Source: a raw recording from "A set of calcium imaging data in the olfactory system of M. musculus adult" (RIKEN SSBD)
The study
In vivo two-photon GCaMP imaging in adult mice of olfactory sensory neuron cell bodies, their axon terminals in glomeruli, and mitral/tufted (M/T) cell dendrites and cell bodies. The collection compares activity during nasal airflow (natural breathing, artificial sniffing or continuous flow) and during odors at several dilutions.

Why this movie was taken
It is one recording of many, from the olfactory bulb at M/T cell bodies expressing GCaMP6f (brighter when calcium rises). The odor, benzaldehyde, is inferred from the file label "Bz". Dilution, airflow condition, odor onset and breathing phase are unknown. Both panels show the same 509 x 24 µm strip, 0.66 µm per pixel. Top: fluorescence in gray, fixed contrast, lightly smoothed. Bottom: dF/F against the mean of 20-25 s, blurred by 3 µm: black no change; red, yellow, white increasing; blue, cyan decreasing. The 471 frames, 0.106 s apart, cover 20.0-69.9 s of a 70 s recording. Each averages three scans, so faster changes are smoothed. Detector offset is not subtracted, and motion and bleaching are not corrected, so drift can mimic signal change. The baseline may not be stimulus-free.

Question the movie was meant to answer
Does fluorescence at the M/T cell body level change during this recording, and if so where, when and in which direction?

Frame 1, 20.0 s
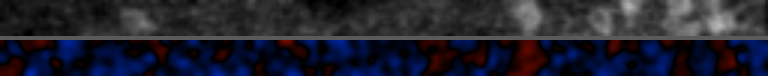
Mitral and tufted cells are the output neurons of the olfactory bulb. Each typically sends one apical dendrite to a single glomerulus, where it is excited, directly and via local tufted cells, by sensory axons sharing one odorant receptor. Periglomerular and granule cells inhibit it, so an odor can raise or suppress its firing. Spikes open voltage-gated calcium channels, and GCaMP6f brightens as calcium enters the soma; a fall below baseline can report lost spontaneous firing, though less sensitively. Airflow also matters, because it carries odor to the nose and can itself stimulate sensory neurons mechanically. The recording tests whether these somata change their calcium, presumably to benzaldehyde, whose onset is unknown.

At present the population appears to be near its resting level. Several rounded profiles about 15-20 µm across, the size of M/T somata, cluster toward one end of the strip, and one has a dim centre, as expected when GCaMP is excluded from the nucleus. Fainter signal between them is probably neuropil and out-of-focus cells. Most dF/F is weak mottling unrelated to cells, consistent with noise. One bright soma lies slightly above its 20-25 s mean across a cell-sized patch, possibly from spontaneous or breathing-linked firing, but a small tissue shift could do the same.

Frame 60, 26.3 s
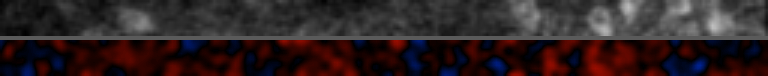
The mitral and tufted somata show no sustained, cell-specific calcium response in this interval. Instead, cells and the neuropil between them rise and fall together in a steady rhythm of about 0.6 s (1.67 Hz), swinging roughly 5% either side of the mean. Breathing- or airflow-linked input reaching many glomeruli could impose it, since M/T cells and their sensory input lock to the sniff even without odor [PMC7378796]. Anesthetized rodents usually breathe at 2-4 Hz [PMC7378796], so so regular and slow a beat may be imposed airflow. Blood flow or axial movement at that rhythm could also contribute, because dim neuropil takes part, but the cells show no sideways displacement in step with it.

The rhythm is not perfectly simultaneous. The two neighboring somata with dim nuclei peak about 50-60 ms after most of the strip, as different glomerular input or slower somatic calcium might allow. The isolated soma far from the cluster swings more strongly than average, so its brightening at 25.2 s is one cycle rather than a separate burst. No odor-evoked excitation or suppression can be identified yet.

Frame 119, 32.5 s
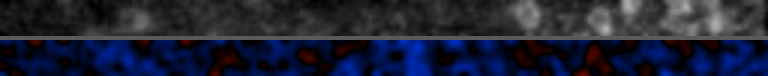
The M/T population and surrounding neuropil keep the same 0.6 s rhythm, without a sustained odor-like response. They rise to or above baseline in each cycle and dip about 6-8% below it between, so the lows at 28.4, 30.4 and 31.5 s are phases of the rhythm rather than long depressions. Beneath it, the level averaged over cycles slips by only a few percent. Bleaching, slow drift or a slight fall in tonic drive could cause that.

The cells do not share the slow slip equally. The two neighboring somata with dim nuclei stay slightly above baseline on average, the one nearer the cluster most, while the isolated soma and the far end of the cluster sink furthest. The pair also continue to peak about 60 ms after the rest, which keeps them raised when the strip is already falling, as at 28.4 s. Different glomerular input or local inhibition could separate the cells, but slow drift of the tissue could produce similar small differences. The isolated soma's fall at 31.5 s is the low point of its large swing.

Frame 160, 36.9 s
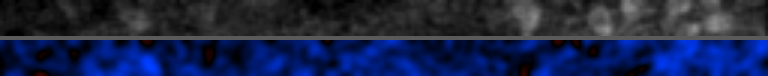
The mitral and tufted somata still show no sustained response, and the 0.6 s rhythm continues through seven or more cycles. The low at 33.3 s, the recoveries near 34.1 and 35.4 s and the low at 36.9 s are its troughs and peaks, so they give no sign of odor-evoked suppression. Peaks now only just reach the 20-25 s mean and troughs fall 6-10% below it, continuing the slow slip in the cycle-averaged level. Bleaching, drift or lower tonic input could cause that slip; the rhythm itself fits recurring airflow-linked input, with blood flow or axial movement as alternatives.

The two neighboring somata with dim nuclei rise most at 35.4 s and remain near or above baseline at 36.1 s, when the somata beyond them are low. They lag the population by about 60 ms and hold a slightly higher average level, so no extra burst of firing is needed to explain this. The isolated soma and the cluster's somata are among the lowest regions at 36.9 s, but that moment is a trough of their cycle, and lost spontaneous firing cannot be inferred from it.

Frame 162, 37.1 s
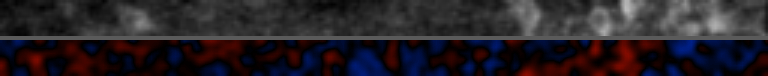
The M/T cells and surrounding neuropil climb out of the shared dip within about 0.2 s, from about 10% below the mean at 36.9 s to near baseline at 37.1 s. This is the rising half of another 0.6 s cycle, so the low was not a lasting suppression. The isolated soma recovers with the rest, and the far end of the cluster only partly, in keeping with its lower average level.

GCaMP6f can brighten this quickly, so a fresh inhalation or airflow pulse exciting many glomeruli could drive the rise. Blood flow or slight axial movement tied to the same rhythm could also lift cells and neuropil together. The clearest local excess appears at 37.1 s in the soma just beyond the two with dim nuclei. This cell normally swings strongly, so a slightly larger burst in this cycle is possible, but one peak does not make a response. No odor response is established.

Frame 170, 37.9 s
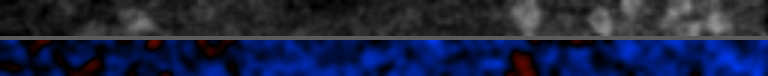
The M/T somata and neuropil peak at 37.2 s, fall by 37.4 s, recover to near baseline at 37.7 s and are falling again by 37.9 s, so this short interval holds more than one full turn of the 0.6 s rhythm. The population is cycling, not holding a response. Rise and fall each take about a quarter of a second, as expected when a brief shared pulse of input recurs faster than GCaMP6f can fully settle; blood flow or axial movement at the same rate remains possible because dim neuropil follows.

The soma just beyond the two with dim nuclei stands out at 37.2 s, about 20% above its mean, but its excess is gone by 37.4 s, so it could reflect a stronger burst in one cycle. The isolated soma recovers at 37.6-37.8 s with the rest. The dim-nucleus soma farther from the cluster is still slightly positive at 37.9 s because it peaks later than the population. The far end of the cluster stays low even at the 37.7 s peak, through its lower average level; that does not establish odor-evoked suppression.

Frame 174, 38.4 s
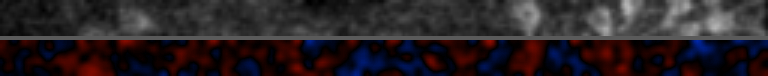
The M/T somata and neuropil complete another turn of the 0.6 s rhythm, deepest at 38.0 s and back to mostly small increases at 38.4 s. The peaks at 37.2, 37.7 and 38.4 s follow at the interval seen since the start, so this is one more cycle rather than a sustained response. Airflow-linked drive to many glomeruli fits so regular a beat. Blood flow or axial movement locked to breathing could add to it.

The isolated soma falls and rises almost in step with the population, reaching baseline by 38.4 s. The far end of the cluster trails slightly at 38.3 s, partly because some of its somata peak a few tens of milliseconds later and partly because their average level is lower. The dim-nucleus soma farther from the cluster is raised across much of its body at 38.4 s, about 8%, its usual peak within the cycle. None of these offsets persists, so neither lasting inhibition nor odor-driven excitation is supported.

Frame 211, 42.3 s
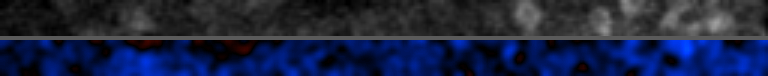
The M/T somata and neuropil keep cycling at 0.6 s, with no lasting low. Between troughs about 6-8% below the mean, the strip returns to or just above baseline near 39.0, 39.5, 40.2, 40.8, 41.3 and 42.0 s; the lows at 40.4, 41.0, 41.7 and 42.3 s all fall between those peaks. Repeated airflow-linked excitation remains the simplest biological source, with blood flow or axial movement as alternatives. Averaged over the cycles, the population sits a few percent under its 20-25 s level, consistent with slight bleaching, drift or lower tonic drive.

The two dim-nucleus somata are still positive at 41.0 s while the strip is low. They lag it by about 50 ms and average slightly above most other cells, so this is a timing difference rather than prolonged firing. One soma within the cluster reaches the deepest lows, about 25% at 41.0 s, and averages below its neighbors. Some loss of spontaneous firing is possible, but it too rises and falls with each cycle, and slow drift could lower its signal. The isolated soma swings strongly but stays in step.

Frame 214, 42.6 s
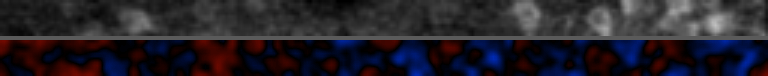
The M/T somata and neuropil rise from about 8% below the mean at 42.3 s to near baseline at 42.5-42.6 s, the upward half of another 0.6 s cycle. The low was a trough of the rhythm, not a suppression that ended. The cluster soma with the deepest trough returns to its mean by 42.5-42.6 s, so its low did not persist either.

Recovery is uneven: neuropil around and beyond the isolated soma becomes slightly raised, the isolated soma itself reaches baseline, and the far end of the cluster is still a little low at 42.6 s. The two dim-nucleus somata are the last to lift, in keeping with their habit of peaking some tens of milliseconds after the rest. An airflow pulse reaching glomeruli with different strength and delay could do this, since GCaMP6f rises fast enough; breathing-linked blood flow or axial movement could still contribute. No odor response is established.

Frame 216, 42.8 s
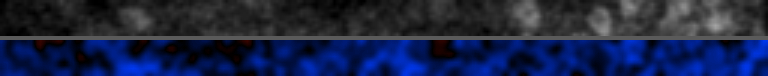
The M/T somata and neuropil fall together from near baseline at 42.6 s to about 9% below the mean at 42.8 s, the downward half of the same 0.6 s cycle. It repeats the timing and depth of earlier troughs, so it needs no new inhibition or sudden loss of drive. Between airflow pulses, GCaMP6f would decay in cells and processes alike; blood flow or axial movement at the breathing rhythm could deepen the shared fall.

The isolated soma falls clearly, as its larger swing predicts, and the two dim-nucleus somata are low too. Neuropil beyond the isolated soma, toward the cluster, is still raised at 42.7 s but keeps only traces by 42.8 s, so its excess was not a sustained local response. Averaged over recent cycles, the population lies about 4% below its 20-25 s level, so slight bleaching, drift or a slow fall in tonic drive is present beneath the rhythm. No odor-specific suppression is established.

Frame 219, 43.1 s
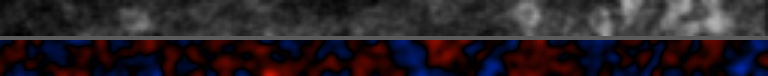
The M/T somata and neuropil rebound together, from a trough at 42.8-42.9 s through a mixture at 43.0 s to mostly small increases by 43.1 s. This peak comes about half a second after the last, in keeping with the 0.6 s rhythm that has run since 20 s, and is no larger than earlier ones. Recurrent airflow-linked excitation could raise many cells this fast; blood flow or axial movement at the same rhythm remains an alternative. Individual peaks regain the 20-25 s mean, but the average over each cycle stays a few percent below it, so slight bleaching or drift still fits.

The two dim-nucleus somata separate in this cycle: the one farther from the cluster is about 6% up, while its neighbor stays just below baseline. Both usually peak later than the population, so unequal input in a single cycle, or noise, could explain the difference. The isolated soma returns only to about baseline, as its lower average level predicts. No odor response is established.

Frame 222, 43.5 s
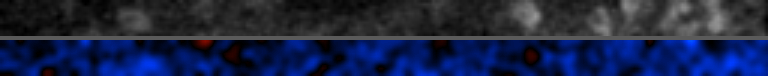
The M/T somata and neuropil fall from the 43.1 s peak through a mixture at 43.3 s to about 9% below the mean at 43.5 s. The drop takes about 0.3 s, half a cycle of the continuing rhythm, and is no slower or deeper than those before it. GCaMP6f decaying between airflow-linked inputs would give such a fall, but dim neuropil sinks with the cells, so breathing-linked blood flow or axial movement cannot be excluded.

The isolated soma is among the lowest regions at 43.5 s, as is the far end of the cluster; both have sat lowest at recent troughs. The dim-nucleus soma farther from the cluster holds its excess longest, still 6% up at 43.3 s and near baseline at 43.5 s, because it peaks about 50 ms after the population. Continued firing is not needed to explain it. No odor response is established.

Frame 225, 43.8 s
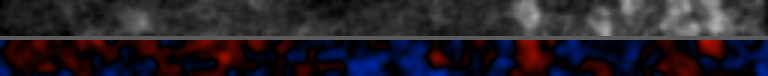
Most M/T somata and neuropil rise again on schedule, but one profile in the cluster has begun to break from the rhythm. The strip lifts from its trough at 43.5-43.6 s to about baseline at 43.8 s, another 0.6 s cycle and no larger than before. Airflow-linked drive, or blood flow and movement at the breathing rate, could supply it.

The exception lies at the upper end of a pair of bright profiles in the cluster. It is already about 10% up at 43.6 s, when its neighbors are at their lowest, and climbs to nearly 20% by 43.8 s, beyond what its own earlier cycles predict. The soma below it is still following the shared beat. The upper profile may therefore be a separate cell or process that receives input earlier; a small displacement is possible, but the landmark somata hold their positions. The dim-nucleus soma farther from the cluster is also about 11% up at 43.8 s, close to its ordinary peak. The isolated soma returns only to about baseline. This is at most the start of a response.

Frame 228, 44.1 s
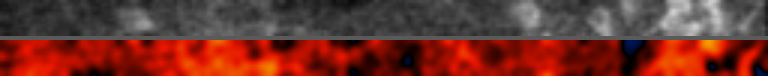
The M/T somata and neuropil now brighten together more strongly than at any moment described so far, the best candidate yet for a stimulus-driven response. The rise builds over about 0.3 s: neuropil beyond the isolated soma exceeds its usual swing at 43.9 s, most of the strip follows at 44.0 s, and by 44.1 s the strip averages 21% up with cluster somata near 30-40%. The early riser in the cluster is already above 50%. Strong input to many glomeruli, from odor or a change in airflow, could recruit cells this way, with dendrites and out-of-focus cells adding the neuropil signal.

The response is uneven. The dim-nucleus somata rise only modestly, while the soma just beyond them stays slightly below its mean, through local inhibition or later input. A thin process, probably a neurite, becomes clearer at the far end; because the landmark somata keep their positions and shapes, calcium entering that process explains it better than movement. The timing breaks the half-second pattern, and persistence beyond the next cycle would favor a real response.

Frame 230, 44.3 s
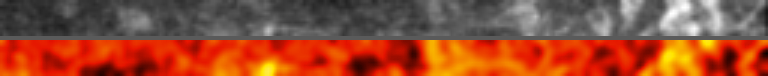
The M/T population keeps brightening, strengthening the case for a real stimulus-driven calcium rise. About half a second after it began, when earlier rebounds were already falling, nearly the whole strip is above its 20-25 s mean and still climbing, averaging 37% up at 44.3 s. Continued firing would let calcium build this way.

The gain is now strongly regional. The brightest somata in the cluster reach 60-70%, a compact profile between the isolated soma and mid-strip becomes a local peak, and tissue on the near side of the dim-nucleus somata jumps at 44.2 s behind a sharp border. The isolated soma and the dim-nucleus pair gain only about 20-35%. Such differences fit unequal glomerular input, perhaps to benzaldehyde, and argue against a uniform brightness change. The established somata stay within about a micrometre of their earlier positions, so the newly bright tissue behind the border probably contains cells or processes that were dim at rest rather than ones carried into view.

The soma just beyond the dim-nucleus pair moves above baseline by 44.2 s, so its lag looks like delayed input rather than inhibition.

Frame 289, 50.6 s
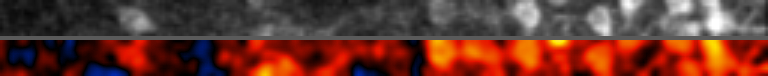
The M/T somata now hold a multi-second calcium elevation far outlasting the 0.6 s rhythm. The initial surge peaks at 44.3-44.5 s, falls to about 22% by 45.2 s, and then stays near 20-30% across most of the strip through 50.6 s; only neuropil at the end around the isolated soma sinks to near baseline. Continued odor- or airflow-driven firing is the likeliest cause, since GCaMP6f would decay well within six seconds without it.

The cells respond with different time courses. Several cluster somata are near maximal within half a second, and a soma cut by the strip's edge near the dim-nucleus pair is raised from 44.5 s. The dim-nucleus pair drop back to roughly 10% around 45 s, then climb to about 45-50% by 46.9 s, later input or release from inhibition being possible reasons. One early cluster soma fades from about 75% to 20% by 50.6 s, as adaptation would allow.

The shared rhythm now splits: the isolated soma and early cluster somata peak about 70-120 ms before the strip's mean, the dim-nucleus pair about 130 ms after. Such staggered timing fits inhalation-locked M/T firing, which varies in latency between cells [PMC6597857], and a common optical change does not. Landmark somata hold their positions, so a focus shift is unlikely. The profile behind the sharp border is a rounded soma with a dim nucleus, probably quiet at rest.

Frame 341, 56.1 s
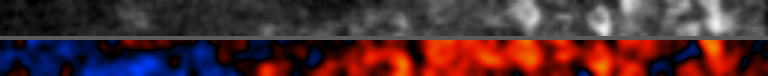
The M/T population keeps its calcium elevation to almost 12 s after onset, then begins to lose it at about 55.8 s. Until then the strip averages 15-20% above its mean, and both dim-nucleus somata hold about 25-45%, which fits continuing input with some adaptation. Cells still fire, or at least fill with calcium, at staggered phases of the 0.6 s rhythm: the isolated soma and a cluster pair peak about 90-150 ms before the strip's mean, the dim-nucleus somata about 130 ms after, and the edge-cut soma near them later still. The cluster pair's alternating highs and lows are therefore successive phases of an airflow-locked cycle.

The fall is not simultaneous. The isolated soma and the early-phase cluster somata decline from 55.8 s without their next full swing, while the dim-nucleus somata reach a last high at 55.9 s. An inhalation-locked input ending would leave cells in such an order. However, the isolated soma drops well below its mean by 56.1 s and blurs while a ring-like profile, probably another soma, appears between it and the dim-nucleus pair, so the tissue is also shifting or tilting in depth there. That soma's deficit therefore does not show inhibition.

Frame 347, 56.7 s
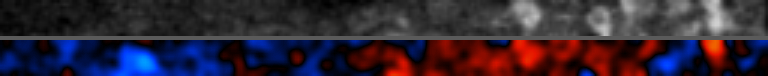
The M/T somata and neuropil lose most of what remains of their calcium elevation. The strip, near 19% at 55.8 s, holds about 10% until 56.4 s only because a peak of the 0.6 s rhythm falls there, then drops to its 20-25 s mean by 56.7 s. The decline now outlasts one cycle and this peak is about half the last, so it differs from an ordinary trough. Loss of the stimulus, roughly 12 s after the rise began, with GCaMP6f decaying, is the likeliest cause. Both dim-nucleus somata are still 15-25% up, the one farther from the cluster more so, in keeping with their late timing.

The upper profile of the bright cluster pair remains about 40% up as the soma below it falls toward baseline; these have behaved as separate profiles, so prolonged firing in one is possible. A neighboring soma drops below baseline.

The isolated soma deepens its deficit across a compact patch to about 29% and almost vanishes from view by 56.7 s, as the ring-like profile persists. A cell slipping out of the focal plane explains this better than suppression. The depth change coincides with the end of the response and probably steepens the measured fall, though the dim-nucleus somata fall without changing shape.

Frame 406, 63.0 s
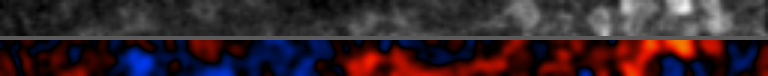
The M/T population settles near its starting level after the long elevation, while one cluster soma climbs. Both dim-nucleus somata decay to within about 10% of their mean by 58.4 s and stay there, and the strip again swings a few percent around baseline at 0.6 s; the shared dip at 60.9 s is one trough. The staggered timing narrows too: the pair now trail the strip by only about 20-35 ms. The upper profile of the bright pair alone keeps 30-40%, fading slowly, so some firing or input may outlast the response.

In the cluster, a soma cut by the strip's edge, strongly raised during the response and below its mean at 56.7 s, brightens from about 57.2 s and levels off at 40% from 62 s. Delayed or renewed firing is possible, but it now swings little with the rhythm it followed before, its bright outline is smaller, and a deficit lies just beneath it. A second, tonically bright cell moving into the plane would fit as well.

The isolated soma's patch is lowest near 57-58 s and then eases gradually, from about 30% to 20% below its mean by 63 s. The ring-like profile beside it stays visible, so this looks like a depth change slowly reversing rather than suppression lifting.

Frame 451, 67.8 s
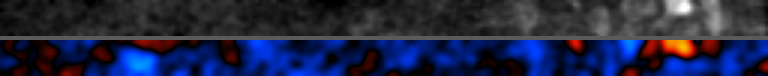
The M/T population cycles near baseline until about 67.4 s and then begins a new fall, while one cluster soma, the one cut by the strip's edge, stays about 40% raised throughout. The lows at 64.6 and 66.9 s are ordinary troughs of the 0.6 s rhythm. The dim-nucleus pair and most cluster somata lie within about 10% of their 20-25 s mean, so little of the earlier elevation remains; the upper profile of the bright pair fades from about 25% toward 10-20%. The edge-cut soma scarcely follows the rhythm and the low beneath it persists, so continued firing and a brighter cell lying in this plane remain alternatives.

The isolated soma partly returns. Its outline is recognizable again by 64-67 s, at the same place and about 18% below its mean, which supports a depth change, since reversed, over lasting suppression.

From 67.4 s this recovery is lost: the isolated soma blurs again, its deficit deepens to about 30% by 67.8 s, the ring-like mid-strip soma loses its remaining excess and the dim-nucleus somata drop by about 10-15%. Fading input would lower calcium, but so many outlines softening together point to another movement.

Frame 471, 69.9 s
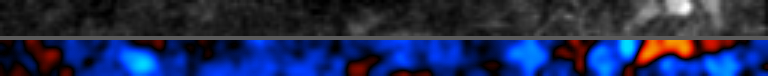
The tissue probably shifts in depth at the end of the recording, so the new local rises and falls mostly report which cells are in focus. Between 67.8 and 68.1 s, a thick oblique process, probably a dendrite, becomes distinct beside the bright cluster soma, and a thin branching neurite becomes clear by 68.5 s. Both carry dF/F increases matching their shapes, while the two dim-nucleus somata lose definition and leave cell-sized deficits that deepen to about 35% by 69.9 s. Firing could brighten a dendrite, but would not make neighboring somata vanish so abruptly; inhibition alone would not blur them either.

The shared 0.6 s rhythm, present until about 67.3 s, is no longer detectable across the strip as a whole, and is weaker in dim neuropil. Airflow or breathing may have paused or changed as the tissue moved, though two seconds in a new plane cannot settle this.

The edge-cut soma stays bright, strongest near 68.4 s, so continued firing remains possible, though the shift weakens its late excess as evidence. The isolated soma's deficit deepens without its return. Late suppression is not established; the strongest response remains the elevation from 44 to about 56 s.

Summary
Mitral and tufted cells carry the olfactory bulb's output. Sensory axons excite their apical dendrites in glomeruli, while periglomerular and granule cells inhibit them; spiking admits calcium, which brightens GCaMP6f. From 20 to about 43.6 s, somata and neuropil rose and fell together by roughly 5% in a steady 0.6 s (1.67 Hz) rhythm, over a slow decline of a few percent; the low at 37.9 s and the rebound at 43.1 s are phases of it. Airflow-linked input fits, though blood flow or axial movement could contribute. One cluster profile departed from the rhythm at 43.6 s, and from 43.9 s the whole strip climbed to 37% by 44.3 s. After that surge a plateau of about 15-30% lasted to 55.8 s. Several cluster somata rose at once, while the dim-nucleus pair reached their full level only by about 47 s, and cells took up different phases of the rhythm. Continued odor- or airflow-driven firing is the likeliest cause. Most cells lost the elevation between 55.8 and 58 s, as a depth change hid the isolated soma, which partly returned by 64-67 s. One edge-cut soma climbed from 57 s and stayed bright. From 67.4 s the tissue shifted again, and the deficits at 69.9 s do not establish suppression.

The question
Yes. Fluorescence at the M/T cell body level changes, and the main direction is up. It rises across the strip from 43.9 s and lasts about 12 s, to roughly 56 s. It is strongest in the cluster (60-75%), reaches 45-50% in the dim-nucleus somata and about 20-30% in the isolated soma; 50.6 s shows it against 20.0 and 43.1 s. Landmark somata kept their positions and shapes until 55.8 s, and cells differed in onset, adaptation and phase, so neuronal calcium explains it better than a focus change. Its abrupt start and end suggest a delivered stimulus, but without odor and airflow timing it cannot be assigned to benzaldehyde. A smaller rhythmic change runs from 20 to about 67 s. Decreases, in the isolated soma from 56 s and in several cells from 67.4 s, coincide with loss of focus.

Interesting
1. Before 44 s, the measured somata peaked within about 70 ms of one another in each cycle; during the elevation their peaks spread over nearly 400 ms of the 600 ms cycle, while the strip's average swing shrank. Inhalation-linked M/T responses are known to vary in latency and duration between cells [PMC6597857], so odor input may be setting each cell's phase. Confidence is moderate, because airflow was not recorded and each image averages about 0.1 s. Recording airflow with unaveraged frames, and imposing sniffs at other rates, would test it.

2. At 50.6 s, a rounded soma with a dim nucleus stands out just inside the sharp border, where little was visible at 20.0 s. It appeared with the rise and faded with its end while its neighbors held still, so it is probably a quiet neuron recruited by the stimulus. Confidence is moderate; repeated trials with a calcium-independent label would confirm it.

3. One edge-cut soma brightened from 57 s and stayed raised, but scarcely followed the 0.6 s rhythm it had shared during the elevation. It could be firing tonically, or be a different, brighter cell moved into the plane. Confidence in either is low, since it followed a depth change. Volumetric imaging with motion correction would separate these.

